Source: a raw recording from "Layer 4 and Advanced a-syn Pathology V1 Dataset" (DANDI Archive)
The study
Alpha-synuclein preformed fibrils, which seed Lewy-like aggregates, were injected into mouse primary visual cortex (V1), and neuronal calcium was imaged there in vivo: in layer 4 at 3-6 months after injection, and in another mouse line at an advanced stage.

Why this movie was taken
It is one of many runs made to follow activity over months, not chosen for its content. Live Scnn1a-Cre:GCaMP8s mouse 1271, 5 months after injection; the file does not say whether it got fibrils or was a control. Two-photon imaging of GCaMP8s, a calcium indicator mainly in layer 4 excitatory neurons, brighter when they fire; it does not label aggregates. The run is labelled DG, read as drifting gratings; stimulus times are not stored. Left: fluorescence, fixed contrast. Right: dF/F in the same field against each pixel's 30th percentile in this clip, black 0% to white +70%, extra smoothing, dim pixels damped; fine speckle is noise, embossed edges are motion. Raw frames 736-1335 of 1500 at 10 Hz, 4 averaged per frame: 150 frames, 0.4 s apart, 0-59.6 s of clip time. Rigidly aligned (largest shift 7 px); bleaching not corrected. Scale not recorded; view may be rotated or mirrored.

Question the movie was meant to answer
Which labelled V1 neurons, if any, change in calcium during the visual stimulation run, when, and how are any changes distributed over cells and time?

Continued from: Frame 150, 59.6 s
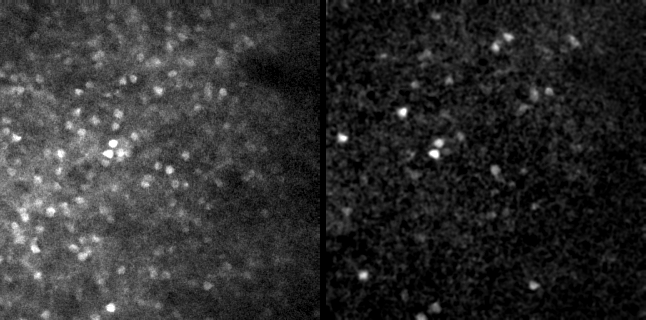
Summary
Layer 4 excitatory neurons receive thalamic and recurrent input. Spiking admits calcium, GCaMP8s reports it, and extrusion restores baseline, so each soma's brightness tracks its recent firing. The population began quiet at 0 s, then scattered cells fired in turn, many for only a second or two. Small multi-cell bursts came at 18.0-18.8 s in the densely labelled flank, at 24.0-25.2 s, at 32.8-34.4 s and at 44.0-44.4 s. One flank neuron stayed raised from about 30 to 43.6 s, with a dip near 36 s and a peak at 38.8 s, probably through repeated spiking. Before 44 s only two or three of some 290 labelled somata were clearly raised on average. Two much wider episodes followed, at 48-55 s and 57-59.6 s, with about 20 somata raised together at their peaks. Both coincided with sideways displacement of the tissue, probably from body movement. A central-cluster neuron, strong near 50.8 s, surged again at 56.4 s and its touching neighbour joined by 58.0 s; both were still raised at 59.6 s. Most labelled cells showed no clear response, and there was no whole-population event.

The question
The movie answers this partly. It shows which somata change and when: a sparse, shifting minority, about one in five somata over the clip, spread across the flank, central cluster, sparse tissue and the side near the vessel-like zone. Activity is uneven in time, concentrated in the last 12 s, and staggered between cells. Many cells are re-engaged, such as the flank cell of 1.6-5.2 s at 15.6 s and the vessel-side cell of 38.4 s at 48.4 s. The clearest evidence is at 18.0, 38.4, 44.4, 48.4-54.4 and 56.4-59.6 s, where compact somata far exceed their surroundings; 0 s shows the quiet state. Field-wide lifts, mostly light-level-like, and late displacement make weak rises and exact decay rates uncertain. Without stimulus times, no response can be assigned to a grating or separated from spontaneous or movement-related firing, and this single animal of unstated treatment says nothing about alpha-synuclein.

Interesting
First, recruitment widened sharply after 48 s, twice, each time as the tissue was displaced. Running increases calcium transients in V1 excitatory neurons of mice viewing gratings, with no significant difference between layers 4 and 2/3 (PMC5030095), so a movement-linked gain change would fit; a stimulus change or axial motion could contribute. Rises without matching dips, continued recruitment after the tissue largely settled at 51.2 s, and near silence at 56.0 s while it was still slightly displaced argue against motion as the whole cause. I am fairly confident of the widening, less of its cause. Running, pupil and stimulus records with axial-motion control would test it.

Second, the touching central neurons began about 1.6 s apart (56.4 and 58.0 s), then stayed active together. One fired strongly near 50.8 s without the other, yet both rose weakly at 26.8 s. They may differ in tuning while sharing some input. I am fairly confident of the separate onsets, less of the cause. Stimulus-aligned repeats, with neuropil and spill correction, would test it.

Third, response durations varied widely, from about a second to the flank neuron's roughly 14 s. This could reflect different input, adaptation or excitability, or calcium handling. The variation is likely real, its cause unknown. Targeted recording of spikes with imaging would separate firing from clearance.

